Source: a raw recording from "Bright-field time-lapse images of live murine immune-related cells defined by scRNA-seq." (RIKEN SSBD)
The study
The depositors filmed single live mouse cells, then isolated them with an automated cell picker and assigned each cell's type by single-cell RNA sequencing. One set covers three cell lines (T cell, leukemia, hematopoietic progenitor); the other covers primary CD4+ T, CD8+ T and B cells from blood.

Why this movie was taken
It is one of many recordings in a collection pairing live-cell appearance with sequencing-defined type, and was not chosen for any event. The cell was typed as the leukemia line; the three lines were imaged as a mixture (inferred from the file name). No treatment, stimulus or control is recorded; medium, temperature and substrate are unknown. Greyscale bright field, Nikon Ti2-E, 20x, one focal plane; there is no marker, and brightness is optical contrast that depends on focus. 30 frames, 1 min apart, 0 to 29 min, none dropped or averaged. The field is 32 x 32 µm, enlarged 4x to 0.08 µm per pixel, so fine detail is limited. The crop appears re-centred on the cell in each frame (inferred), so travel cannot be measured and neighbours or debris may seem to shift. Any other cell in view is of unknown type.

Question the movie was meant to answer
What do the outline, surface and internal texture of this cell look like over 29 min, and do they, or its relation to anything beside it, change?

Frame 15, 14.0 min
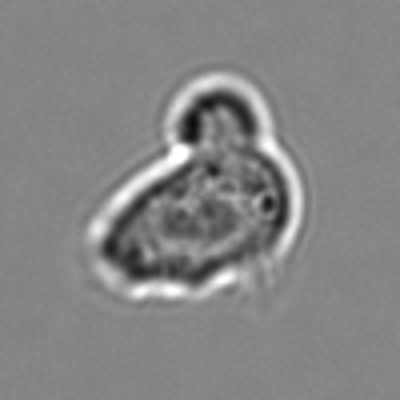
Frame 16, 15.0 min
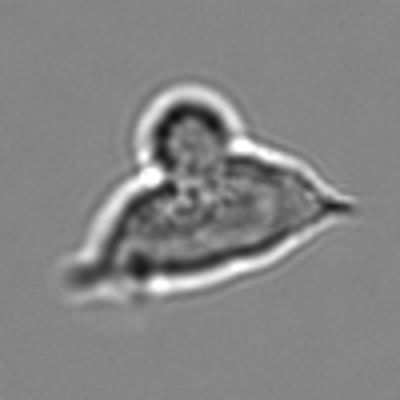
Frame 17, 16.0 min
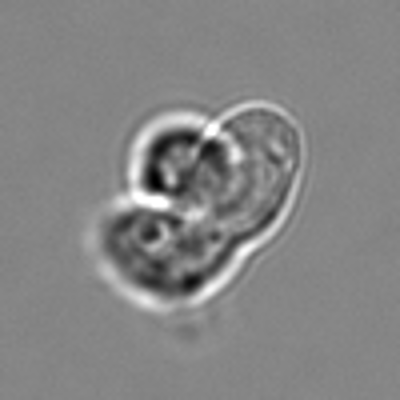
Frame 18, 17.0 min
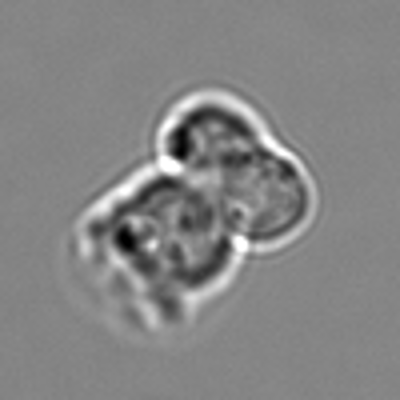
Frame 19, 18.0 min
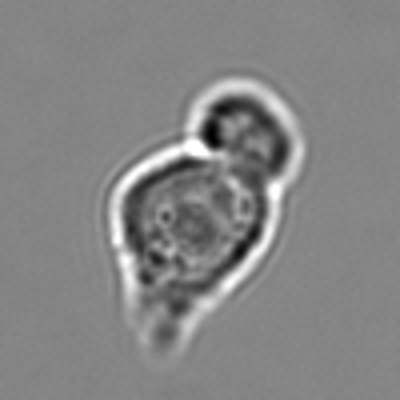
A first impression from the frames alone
Dome swells and its neck looks open as the adjacent lobe disappears, then it shrinks. Seen: at 14-15 min similar mottled texture runs through the dome's neck. At 17 min the dome and smooth lobe share one nearly continuous outline. At 18 min the lobe is gone and the dome is broader, about 7 µm. At 19 min it is under 6 µm, with a pale line across its base. Inference: cytoplasm may flow through a neck that opens and closes, so the dome would be a valved compartment of this cell, such as a uropod. A neck that exchanges content but holds for 29 min would be unusual for a bleb. Tilt, overlap or focus could imitate both the open neck and the size change.

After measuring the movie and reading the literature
Knob on a leukemia cell swells, then shrinks
In one mouse leukemia cell, a rounded knob on its side looked about half as wide again for some three minutes and then returned to its usual size; the simplest reading is the cell's own rear bulging as it takes back a neighbouring protrusion, but overlap is not excluded and flow through an opening and closing neck was not tested.

A smooth round dome sits on one side of a mouse leukemia cell for all 29 minutes. The claim that its neck opens and closes to pass cytoplasm needs a membrane marker, a tracer of flow and depth. This bright-field movie has none, so that claim is untested.

What is seen is one enlargement in one cell. The dome's chord is usually 5.0 um (robust SD 0.28) and reaches 6.9, 8.0 and 7.5 um at 16, 17 and 18 min, then 6.1 and 5.3 at 19 and 20 min; circle fits agree. These are 3 of 30 frames, and in two of them the dome shares its outline with a smooth lobe. Only 18 min shows a large dome with no lobe beside it, and it is oval. The smaller rise at 14-15 min (5.8-5.9 um) is no larger than the dome at 0 min (5.85), so an early onset is not secure.

The line across the base is absent at 14, 15 and 16 min, when 49-83% of random interior lines are as strong; the last of these is affected by the lobe. The line is clear at 13 min and again at 18-22 min. It is also unclear in 5 of 26 other scored frames at ordinary size. Size and line do not go together: at 0 min the dome is as large as at 15 min with a clear line, and it shrinks from 18 to 20 min with a line present. That is against simple gating, although a line need not mean closure. The distance between the cusps cannot tell how wide an internal opening is.

One focal plane could have made much of this. An arc inside the lobe at 16 min may be the dome's edge seen through it, and the halo brightens. Enlargement of the file is unlikely to matter for size, as 2.5 um is about eight original pixels, and re-centring does not rescale. The base line is only a few original pixels thick and depends on focus. No frames were averaged, but one frame per minute leaves the lobe's disappearance unseen.

The event was seen in 0 of 5 other movies. Tails or lobes that pinch and merge were seen by eye in 3 of 5, two leukemia cells and one progenitor cell, so a rear lobe changing shape looks ordinary here.

The record has no paper. The nearest work opened is PMC9090490, on uropod retraction in shape cycles of T cells; PMC6391022 measured cytoplasm moving into blebs as other parts retract. What is left is a single local case. Best reading, about 55%: a rear lobe of this cell taking back a protrusion; overlap about 25%, a separate neighbour about 15%.

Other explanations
1. Overlap or tilt, about 25%. For: an arc inside the lobe at 16 min may be the dome's edge seen through it; f17-18 outlines are shared; f19 is oval; halo brightness rises. Against: at 18 min the dome is broad with no lobe visible beside it, though a lobe hidden above or below it would look the same.
2. A separate small cell or fragment stuck to this cell, about 15%. For: smoother and darker dome, sharp cusps, line at the base in most frames, 29 min of attachment, mixed lines in the dish. Against: two clean frames without a line, shared outline with the lobe. If overlap explains the size, these no longer count against it. A live deforming neighbour is not excluded.
3. Valved compartment, about 3%. For: line lost at 14-16 min and back at 18-22. Against: size and line are uncoupled (f1 large with a line; shrinkage at f19-21 with a line); line unclear in 5 of 26 other frames at ordinary size. The line is not proof of closure, nor its loss proof of opening.
4. Focus alone, about 2%: chord and outer edge both rise by over 2 um at f18-19 while halo width hardly changes, but focus could produce the loss of the line.

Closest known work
Nearest opened: PMC9090490 (passages). Mouse CD8 T cells in 3D matrix cycle about every 100 s between front-widening with uropod retraction and forward extension; the uropod can vanish. Same: rear shape changes within minutes. Differs: whole-cell descriptors, another cell type, no local dome swelling or neck line.
PMC6391022 (opened, passages): zebrafish germ cells, cytoplasm flows into a growing bleb while other parts retract, total volume constant. Same principle as a retracting lobe feeding another. Differs: flow was measured there and not here.
PMC9763939 (opened, passages): confined human B-leukemia lines with pronounced uropods; no swelling or neck event in the passages read.
PMC7010256 (opened, passages): CLL cells with a uropod; none of this.
PMC4328143 (opened, passages): stable balloon-shaped protrusion at the front of zebrafish progenitors, so a lasting round protrusion is not new.
PMC8253594 (abstract only): leader-bleb necks in melanoma cells.
Left as new: a single brief local enlargement of one dome in one mouse leukemia cell, with the base line lost in two clean frames. A valved neck was not described in the passages read, and is not shown here.

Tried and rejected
Cusp-to-cusp neck width as a measure of opening: cusps lie in the halo, so it cannot show or exclude a narrow internal channel; my earlier argument that a wide base speaks against a valve is withdrawn. Onset before the lobe (13-15 min): withdrawn as established, because frame 1 is equally large. Whole-cell mask area (184-241 um2) as a volume check: includes halo and spreading, so conservation was not testable. Lobe against dome area: lobe clear in only two frames. Circle fits at f30 and other3 frame 23 failed visibly. A last search was refused.

